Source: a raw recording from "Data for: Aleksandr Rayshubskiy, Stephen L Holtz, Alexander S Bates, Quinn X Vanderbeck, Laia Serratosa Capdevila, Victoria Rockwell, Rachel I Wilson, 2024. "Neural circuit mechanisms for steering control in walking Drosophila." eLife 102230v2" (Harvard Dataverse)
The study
The authors examine neural circuits for steering in walking Drosophila. This part of the deposit holds 177 volumetric two-photon trials of the central complex, from four experimental and four control flies.

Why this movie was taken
It is one control trial of many, collected for comparison with flies whose P-EN1 neurons are meant to be activated by puffs (presumably ATP) through the P2X2 channel. Inferred from labels: GCaMP6f in E-PG compass neurons (60D05), and a P2X2 transgene without a P-EN1 driver. The fly is inferred to be tethered on a ball; walking is not shown. Top: green, inferred GCaMP6f; magenta, red detector, source unknown. Bottom: green dF/F of the same field, black-red-yellow-white for 0 to 1.6, relative to each pixel's 20th percentile. 250 frames, 0.2421 s each, 0 to 60.5 s. Inferred pump puffs at 2.0, 7.0, 12.6, 18.4, 29.8, 40.8, 51.6 and 58.1 s; dose and site not recorded. Each frame averages 3 volumes of 16 planes, so depths overlap. Smoothed, no motion correction: brain movement can change dF/F. Neuropil, orientation and scale unknown; it may extend out of the field.

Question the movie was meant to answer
Without a P-EN1 driver, does the green signal change in level or position over the trial, and is any change related to the puff times?

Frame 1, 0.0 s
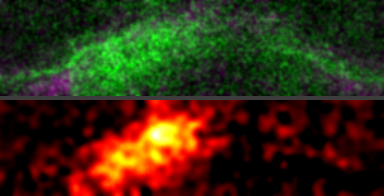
The E-PG compass neurons show one local peak of activity before the first puff, as expected of a fly's internal heading signal. Their inferred GCaMP6f signal is strongest along one flank of an arched neuropil, where dF/F reaches about 1.6, while the other flank stays near its own baseline despite visible indicator there. So E-PG processes span the arch, but calcium is raised in only one sector.

In other work, E-PG cells tile the ellipsoid body and project to the protocerebral bridge. Local excitation and broad inhibition keep a single activity bump in the ellipsoid body, and it persists even in darkness. P-EN1 neurons combine heading with turning signals and feed back to E-PGs with an offset, shifting the bump as the fly turns (PMC5440168). A single peak would fit part of the ellipsoid body better than the whole bridge, which normally carries a peak on each side, but the neuropil is not established.

P2X2 is an ATP-gated cation channel that flies do not naturally make; in fly taste neurons, a P2X2 transgene without a driver gave no ATP response (PMC7237442). Without a P-EN1 driver, the puffs should not depolarize P-EN1, so this trial tests for leaky expression, mechanical effects or sensory responses against spontaneous bump movement. One frame cannot show whether the bump is stable, and walking is not shown.

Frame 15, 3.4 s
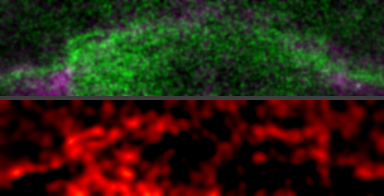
The E-PG compass neurons lose most of their calcium peak, and they do so mainly before the puff. In the initially active flank, dF/F falls from about 1.6 to roughly half within 0.5 s. Until 1.9 s the remaining activity is weak and broad, a band reaching from that flank over the crown and faintly onto the opposite side. It drops further by 2.2 s, just after the 2.0 s puff, and from 2.4 s weak activity gathers again low on the original flank while the upper flank, crown and opposite flank go dark by 3.4 s.

The early fall is fast enough to reflect reduced E-PG firing followed by GCaMP6f decay. In other work, bump amplitude varies with turning speed (PMC5440168), so a pause is possible; the spread may instead mark a weaker bump moving within each averaging time. The gathering low on the flank at the field edge also leaves room for a bump rotated partly out of view. The later drop could be puff-related, but it continues a decline already under way. Thin dF/F streaks along the neuropil's upper rim come as the brain shifts slightly, so they are weak evidence for local activity.

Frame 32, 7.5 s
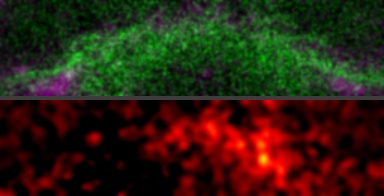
The E-PG compass neurons rebuild a calcium peak low on the originally active flank, shift it toward the crown, lose it, and recover it on the opposite flank before the second puff. The lower flank strengthens steadily from 3.4 to 4.9 s at the field edge, so the earlier loss may partly have been a shift out of view. Activity extends up that flank at 5.1 s and lies on the upper flank and crown by 5.3 s while the base dims. From 5.8 to 6.6 s the whole arch is weak, and the first faint activity afterward is low on the opposite flank. The crown joins by 6.8 to 7.3 s, and the opposite flank reaches dF/F near 0.9 by 7.5 s, with the first flank at baseline.

The climb at 5.1 to 5.3 s fits a bump moving through neighbouring E-PG sectors, probably as the fly turns, with endogenous P-EN input pushing it. The rest of the crossing is less certain: the bump may have passed the crown at low amplitude, collapsed and re-formed, or arrived from E-PGs outside the field, since the opposite base lights up before the crown. Sideways brain shifts are too small to explain the change of flank. The 7.0 s puff cannot have started the crossing; whether it aided the later strengthening is unresolved.

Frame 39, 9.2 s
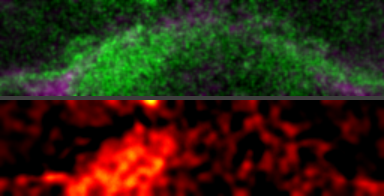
The E-PG compass neurons move their calcium peak back across the arch, reversing the crossing of the previous note. The peak weakens by 7.8 s and is strongest low on the opposite flank at the field edge, so part of it may leave view. From 8.3 s activity spans the crown, then extends down the original flank by 9.0 s, and by 9.2 s it is concentrated there at dF/F near 0.8 while the opposite flank approaches baseline.

The intermediate positions favour a bump passing through neighbouring sectors over independent flashes. The broad band probably combines newly recruited E-PGs with GCaMP6f still decaying in those just left, blurred by volume averaging. A turn opposite to the earlier one could do this, through the P-EN population with the opposite offset.

The return begins over 1 s after the 7.0 s puff; a delayed sensory or behavioural response remains possible, but spontaneous turning suffices. The red-channel landmarks stay nearly in place, so brain movement alone is unlikely to explain the transfer.

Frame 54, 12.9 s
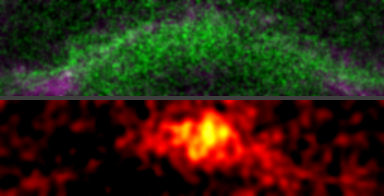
The E-PG compass neurons let their calcium peak sink low on the original flank, then recruit the crown in two steps. By 9.7 s the upper flank has dimmed while activity stays high at the field edge; it weakens there through 11.2 s. A faint band spans the flank and crown at 11.7 s, and the crown reaches dF/F near 1 at 11.9 s. It fades by 12.4 s, brightens again at 12.6 s, and by 12.9 s holds a compact peak near 1.2, with weaker signal trailing onto the opposite flank.

This resembles the 4 to 7 s sequence: the bump probably rotates partly out of view and comes back, although a real drop in amplitude followed by re-formation also fits. The crown dims and recovers in place, which suggests that E-PG drive itself fluctuates, with recurrent excitation rebuilding the peak where it had been.

The crown is first recruited before the 12.6 s puff, so the puff did not start the shift. The second and larger rise begins in the same sample as the puff, leaving a boost possible, but the first puff accompanied a decline, so no consistent response has emerged.

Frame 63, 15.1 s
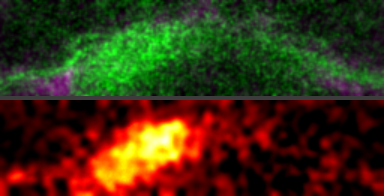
The E-PG compass neurons spread their calcium peak toward the opposite flank, lose most of it, then surge on the original side and carry the peak down that flank. By 13.6 s activity forms a band from the upper original flank through the crown and down the opposite side. Rapid bump movement blurred by GCaMP6f decay and volume averaging could produce this, as could transiently weaker competition between sectors.

By 14.1 s the opposite flank is near baseline and a weak band runs from the crown to the base of the original flank. At 14.6 s weak signal lies on the upper flank and crown. Within one sample, by 14.8 s, that region jumps to dF/F about 1.6, and by 15.1 s the peak has moved down to cover the original flank at about 1.5. Growth where weak activity already lingered suggests renewed E-PG firing amplified by local excitation, and so a real change in amplitude. The downward step that follows looks like a bump moving to neighbouring sectors.

The surge comes about 2 s after the 12.6 s puff, with none in between, so it needs no direct puff effect.

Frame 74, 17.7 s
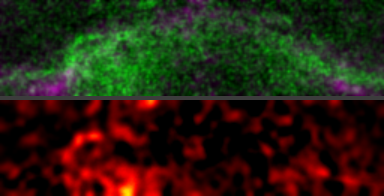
The E-PG compass neurons shift their calcium peak down the original flank, let it weaken, strengthen it there, then lose most of it, all between puffs. By 15.3 s the base of the flank reaches dF/F about 1.4 as the upper flank falls, a handover to neighbouring sectors; by 15.6 s the upper flank is well under 1, a drop quick enough to need reduced E-PG firing there as GCaMP6f decays. At 16.0 to 16.3 s weaker activity remains low at the field edge; it climbs back to about 1.5 at 16.5 to 16.8 s, then fades to a small remnant at 17.7 s.

The opposite flank gains no comparable peak, so after the handover the bump changed strength near one place. Walking pauses and restarts could modulate it this way, but a bump straddling the field edge could mimic such changes. The thin dF/F rim on the upper flank at 17.7 s coincides with a changed outline, so it is probably brain movement.

With the last puff at 12.6 s and the next at 18.4 s, this rise and fall shows how much E-PG activity varies without an immediate puff, the yardstick for judging any puff response.

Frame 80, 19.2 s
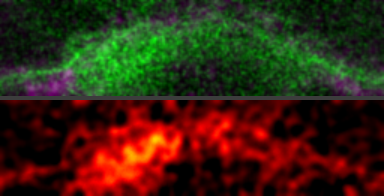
The E-PG compass neurons strengthen the calcium remnant low on the original flank, then shift it up toward the crown. Weak activity stays at the field edge through 18.2 s, brightens to dF/F near 1 at 18.5 s and dips slightly. By 19.0 s it extends up the flank, and by 19.2 s the peak lies mid-flank to near the crown, with weaker signal continuing into the opposite flank. The persistent remnant and ordered climb favour a bump coming back from the field edge through neighbouring sectors, probably during a turn, over re-formation from silence.

The edge brightening coincides with the 18.4 s puff, and the climb follows within about 0.6 s, so a sensory or turning response is possible. Yet a similar climb at 11.7 to 12.1 s preceded its puff, and the 15.1 and 16.5 s rises had no puff close by.

The upper rim streak persists to 18.7 s, then fades as the outline changes, supporting brain movement as its cause.

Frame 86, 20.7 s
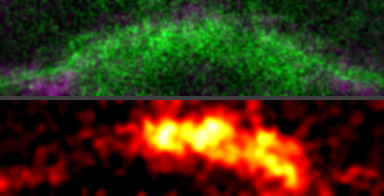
The E-PG compass neurons carry their calcium peak over the crown, let it weaken there, then raise it strongly across the crown and opposite flank together. The lower original flank falls toward baseline by 19.7 s, while weak, patchy signal stays around the crown through 19.9 s. A faint band then reaches down the opposite flank at 20.2 s and climbs to dF/F near 1.6 by 20.7 s.

Since the weak activity stayed in view and grew in place, this dip and recovery look like a real amplitude change, perhaps a pause then renewed walking. Crown and opposite flank rise together, so lingering GCaMP6f decay cannot explain the width; either a wide group of E-PGs is firing or the bump moves within the averaging time. A broad region is not surprising in itself: in other work the bump spans about 100 degrees of the ellipsoid body, with a width that does not change as its amplitude varies with turning speed (PMC5440168).

The surge comes about 2 s after the 18.4 s puff. Recoveries near 4 to 5 s and 15 s had similar delays, but the 11.9 and 16.5 s rises did not, so a behavioural response remains only a guess.

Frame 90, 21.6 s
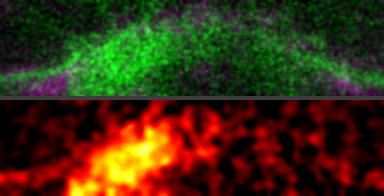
The E-PG compass neurons sweep one strong calcium peak from the opposite flank over the crown and down the original flank in about 0.9 s. The opposite flank weakens as the peak concentrates at the crown by 20.9 to 21.1 s. The peak sits on the original side of the crown at 21.4 s, then runs down that flank to the field edge by 21.6 s. It stays near dF/F 1.6 or above until 21.4 s and dims only modestly afterward.

With no collapse along the way, this is the clearest evidence so far of a bump handed between neighbouring sectors, probably during a fast turn with endogenous P-EN drive. The vacated flank nears baseline within about 0.5 s, so its E-PGs must stop firing promptly, probably through broad inhibition, as GCaMP6f decays. Such speed makes motion blur a likelier contributor to the width at 20.7 s.

The sweep starts over 2 s after the 18.4 s puff, with none during it, so P-EN1 activation by puff is not needed for large, rapid shifts.

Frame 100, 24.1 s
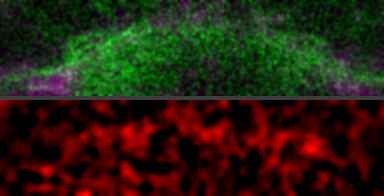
The E-PG compass neurons stop the sweep on the original flank, strengthen the peak there, then let it slide down and nearly vanish. Instead of continuing out of view, the peak spreads back toward the crown and exceeds dF/F 1.6 by 22.1 s. It stays strong along the flank at 22.4 s, retreats low by 22.8 s and fades at 23.3 s. A partial rebound at 23.6 s is gone by 24.1 s, leaving only weak, patchy signal across the arch.

The upper flank dims before the lower, so the bump probably first rotates toward the field edge. The rebound in place suggests that E-PG drive also fluctuates, perhaps with walking. The final loss, within about 0.5 s, fits firing that stops abruptly followed by GCaMP6f decay, but exit from view would look similar; a slight outline change makes faint residual signal unreliable.

The last puff was at 18.4 s and none falls in this interval, so strengthening, shift and loss need no immediate puff.

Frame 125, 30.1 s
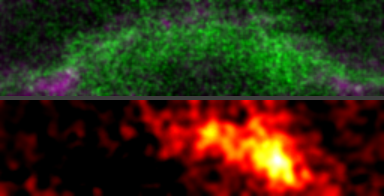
The E-PG compass neurons build a strong calcium peak on the original flank, move it down to the base, lose it, then raise a new one that appears first low on the opposite flank. Activity low at the field edge from 25.0 s surges by 25.8 s into a peak above dF/F 1.6 along the mid and upper flank. By 26.5 s the strongest activity has moved toward the base, where it stays near 1.5 until 27.0 s and fades between 27.2 and 27.7 s. The arch is dim only briefly. Faint signal lies low on the opposite flank at 27.9 s, a band reaches from there to the crown by 28.4 to 28.7 s and stays moderate for about a second, and the opposite flank then doubles to a peak near 1.6 by 30.1 s.

The peak is lost at one base and the next signal appears at the other, with no sweep over the crown between. A bump rotating through E-PGs outside the field, along the unseen part of a ring, would explain this order, though collapse and re-formation remain possible.

The 25.8 s surge comes over 7 s after the last puff, so strong recovery needs no recent one. The new peak is in place over 1 s before the 29.8 s puff, but its sharpest strengthening starts in the same sample as that puff, so a sensory boost is possible and not shown.

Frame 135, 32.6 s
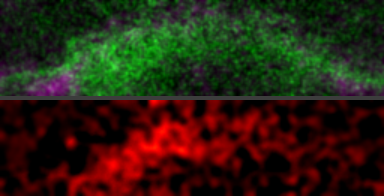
The E-PG compass neurons move their calcium peak from the opposite flank to the crown, hold it there for almost a second, then lose most of it. The opposite flank stays strong through 30.6 s and becomes patchy by 30.9 s; by 31.3 s the crown dominates, while weaker signal lingers behind. The crown exceeds dF/F 1.6 at 31.8 s and remains strong at 32.1 s, so this looks like a turn followed by a fairly steady heading, with local excitation sustaining the bump.

By 32.6 s only a weak band runs from the crown down the original flank. The crown must have lost most of its drive for GCaMP6f to decay this fast. The band's position suggests the bump also resumed moving, at low amplitude or too quickly to build much signal.

The 29.8 s puff brings no abrupt jump: the peak stays on the opposite flank for about 0.8 s. The crown surge comes about 1.5 s after it, so an indirect behavioural response remains possible, but similar shifts occurred far from any puff.

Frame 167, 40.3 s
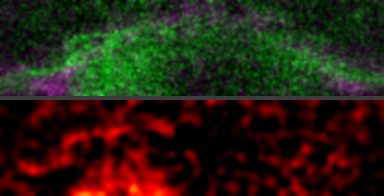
The E-PG compass neurons keep relocating their calcium peak across the arch with no puff in the interval, which makes this a useful baseline for spontaneous movement. The weak band at 32.6 s sinks to the base of the original flank and grows to dF/F near 1.3 by 33.8 s, supporting the idea that the bump had resumed moving. The base fades by 35.0 s while faint signal appears at the crown and opposite flank, and by 35.5 s both are clearly active. The peak then draws back to the crown, near 1.3 at 36.4 to 36.7 s, and slides onto the upper original flank by 37.9 s. Weaker activity returns to the crown and opposite flank at 38.9 s, nearly vanishes at 39.8 s, and reappears low on the original flank at 40.3 s.

The movement from opposite flank over the crown to the original flank at 35.5 to 37.9 s passes through neighbouring sectors in order, as a bump carried by a turn should. The crossings at 35 s and 39 to 40 s happen while the signal is weak, so a dim passage over the crown, a route outside the field, or collapse and re-formation could each explain them. Most bright phases show one contiguous active region, as broad inhibition would enforce.

The original flank is already active before the 40.8 s puff. Thin upper-rim streaks there at 40.3 s probably reflect brain movement.

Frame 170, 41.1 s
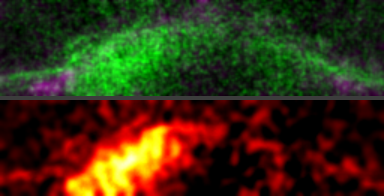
The E-PG compass neurons almost lose their calcium peak, then raise a strong one along the whole original flank within a single sample. Weak activity persists low at the field edge at 40.6 s and is barely above background at 40.8 s. By 41.1 s dF/F reaches about 1.6 from that edge to near the crown, while the opposite flank stays low. GCaMP6f can rise this fast if many neighbouring E-PGs begin firing strongly together, though a bump swept in from outside the field could also fill the flank between samples.

This is the tightest puff-linked rise so far, immediately after the 40.8 s puff. A sensory or startle-evoked turn is plausible; leaky P2X2 is possible but would probably excite E-PGs less selectively. Comparably fast rises at 15.1 and 16.5 s had no nearby puff, so coincidence remains possible. The rim streak disappears by 40.8 s, supporting brain movement, but movement alone poorly explains the broad interior GCaMP6f increase.

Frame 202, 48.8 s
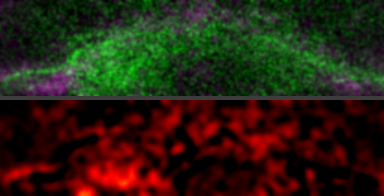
The E-PG compass neurons keep their calcium peak on the original flank for over 5 s, moving it first up, then to the base, then back over the upper flank, before losing most of it. From 41.3 to 42.3 s the peak lies on the upper flank and reaches the crown. By 42.8 s it is at the field edge, where it stays above dF/F 1.6 for much of the time until 46.5 s, the longest hold so far. It dips to about half at 44.7 s, then regrows and spreads up the flank by 45.2 s. A steady heading would explain this, with recurrent excitation sustaining those E-PGs while inhibition keeps the opposite flank low, and the dip suggests that their drive still varies. At 46.9 to 47.1 s the base empties as the peak moves to the upper flank and crown, then weakens there through 48.4 s. A faint remnant lies low at 48.8 s.

The continued shift and single active sector argue against uniform excitation after the 40.8 s puff, though an evoked behavioural change remains possible. The loss comes over 6 s after it.

Thin processes leaving both sides of the neuropil brighten with the flank's base and fade with it, while the red landmarks barely move. Sideways brain movement therefore explains them poorly. E-PG axons toward the gall are one possible source, but their identity is not established.

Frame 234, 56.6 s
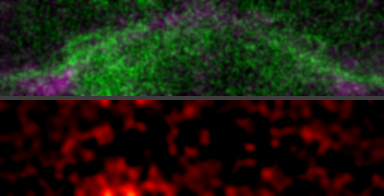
The E-PG compass neurons shift their calcium peak between flanks twice, then settle into the longest dim phase seen so far. Weak activity low on the original flank at 49.1 s gives way within about half a second to a peak near dF/F 1 along the opposite flank at 49.6 s. In between, faint signal lies from the crown into the opposite flank, so the bump probably crossed the crown quickly, in a fast turn. The opposite flank fades to weak activity by 50.1 s. By 51.5 s moderate activity, about 0.7, lies low on the original flank, with a weaker band over the crown into the opposite flank that fits a bump crossing back while GCaMP6f decays behind it.

From 52.5 to 56.6 s dF/F stays low, but not featureless. A weak peak is low on the original flank at 53.5 s, another lies on the crown and opposite flank at 54.9 to 55.2 s, and faint signal returns to the original field edge by 56.6 s. E-PG drive has probably fallen, as in a walking pause, while a dim bump may still move; a bump parked partly outside the field would look similar.

The 51.5 s activity precedes the 51.6 s puff. It persists on the same flank, slightly stronger at 52.2 s, and is lost by 52.5 s. Unlike at 41.1 s, no strong rise follows, which weakens the case for a consistent puff response or leaky P2X2 excitation.

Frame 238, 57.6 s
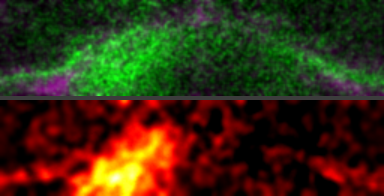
The E-PG compass neurons end the dim phase by rebuilding a strong calcium peak on the original flank, before the last puff. Weak activity low at the field edge spreads only slightly through 57.1 s, extends up the flank with a fainter band toward the crown by 57.3 s, then reaches dF/F near 1.5 along the flank at 57.6 s while that band fades.

The upward spread suggests a bump coming back from the field edge, but the last step mostly strengthens E-PGs already active, so their drive probably rises too, perhaps as walking resumes. Gain on the flank as the crown dims fits local excitation with inhibition of competing sectors. The thin processes on both sides of the neuropil brighten in the same step, as they did with the earlier strong peaks at this flank's base. The red landmarks stay in place, so this probably follows the activity more than sideways brain movement.

This surge takes about 0.5 s, comes 6 s after the 51.6 s puff and precedes the 58.1 s one. Its likeness to the 41.1 s rise makes coincidence more plausible there.

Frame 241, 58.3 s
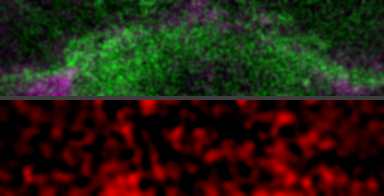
The E-PG compass neurons lose the peak they had just rebuilt, and about half of it is gone by the time the last puff arrives. At 57.8 s the original flank is still strongly active, but its upper part has begun to dim. By 58.1 s dF/F there has dropped to roughly a third of its peak and the base to half, and by 58.3 s only a faint remnant remains at the field edge, with weak scattered signal elsewhere.

These E-PGs probably stop firing abruptly, leaving GCaMP6f to decay, either because the bump slides past the field edge or because its drive collapses, as in a pause. The processes on both sides fade in the same samples, as expected if they follow activity at the flank's base. The red landmarks shift too little for sideways brain movement to explain the loss, though movement in depth is not excluded.

The 58.1 s puff could contribute only to the later part of the loss through startle or motion, because the steepest step precedes or just meets it. Similar losses at 17.7 and 24.1 s had no puff nearby, whereas the 40.8 s puff was followed by a rise. Responses of opposite sign argue against consistent leaky P2X2 excitation.

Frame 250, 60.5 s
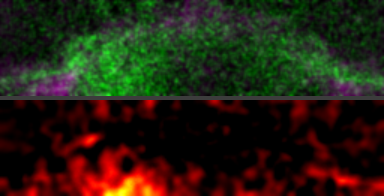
The E-PG compass neurons re-form a moderate calcium peak low on the original flank and keep it there to the end of the trial. Only a faint spot remains at the field edge at 58.8 s. By 59.0 s activity spreads from that edge, and at 59.3 s it reaches partway up the flank at dF/F near 1. It then draws back to the edge, where it stays at about the same level through 60.5 s, while the crown and opposite flank remain near baseline.

Return at the same edge suggests that the preceding loss was a brief exit from view or a dip in drive at nearly the same heading, with recurrent excitation then sustaining these E-PGs. The thin rim streaks are probably brain movement again.

The rise begins within about 1 s of the 58.1 s puff, so an indirect behavioural response is possible. Across the trial, however, E-PG activity changes level and position repeatedly without nearby puffs and shows no consistent puff response, although one trial without walking data cannot exclude weak effects.

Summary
E-PG compass neurons represent heading as a localized bump of activity. In other work, local excitation and broad inhibition maintain it, while P-EN neurons shift it during turns (PMC5440168). Here the GCaMP6f signal usually formed one contiguous active region in an arched neuropil, probably part of the ellipsoid body, but both its position and strength changed repeatedly. It began on one flank at 0 s, was on the opposite flank by 7.5 s and returned over the crown by 9.2 s. The clearest shift was a continuous sweep from the opposite flank over the crown and down the original flank at 20.7 to 21.6 s. Near 27.5 s the peak was lost at the original base and came back first at the opposite base, as if it had passed through an unseen part of the ring. It also stayed put for a while, at the crown around 31.3 to 32.1 s and low on the original flank from about 42.8 to 46.5 s, with one brief dip. It nearly vanished at 24.1 s and was weak from 52.5 to 56.6 s, then rebuilt by 57.6 s, fell by 58.3 s and partly recovered by 60.5 s. Turning and walking pauses probably contributed. Exits from view confound some changes; sideways brain movement was small, but movement in depth is not excluded.

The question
Partly answered. Without the P-EN1 driver, the E-PG signal clearly changes in both level and position. No consistent relation to the puffs is visible: peak signal was higher in the 2 s after five of eight puffs, most at 29.8 and 40.8 s, little changed after 51.6 s, and lower after 2.0 and 58.1 s. The average gain lies near the edge of what shifted puff times give by chance (about the 95th percentile), and position moved no more than chance. Large rises by 14.8, 25.8 and 57.6 s, the loss at 24.1 s and the 20.7 to 21.6 s sweep had no immediate puff. Another trial of this fly with no logged puff had about as many fast rises (10 in 54 s, against 11 in 60 s here). By contrast, in one trial with P2X2 in P-EN1, all four puffs were followed by a large rise, though a second such trial showed none. The tightest coincidence here is the 41.1 s rise, which could be sensory or chance. Eight puffs in one trial, a cropped field and no walking record cannot exclude weak, delayed or heading-dependent effects, or leaky P2X2.

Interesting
1. The bump's strength may vary partly independently of its position. Crown activity faded and recovered in place at 11.9 to 12.9 s, and weak crown activity at 19.9 s strengthened across the crown and opposite flank by 20.7 s, yet the following sweep stayed strong. Walking state could set E-PG gain; in other work bump amplitude varies with turning speed (PMC5440168). Moderate confidence; test by regressing amplitude and phase on ball velocities, imaging the whole ring.

2. The heading signal may keep moving while dim. During the weak phase, faint peaks lay on the original flank at 53.5 s and on the crown and opposite flank at 54.9 s, before the strong return on the original flank at 57.6 s. Weak E-PG activity or partner neurons could carry position, but noise and exits from view are possible. Low confidence; test with whole-ring imaging plus voltage recording during pauses.

3. The original flank held the peak in about 70% of the clearly active frames. This could reflect a preferred heading, a turning bias or uneven E-PG excitability. Low confidence, since field placement, the brighter resting indicator on that flank and the pixelwise baseline could cause it; test by comparing bump occupancy across trials and after rotating a visual cue.

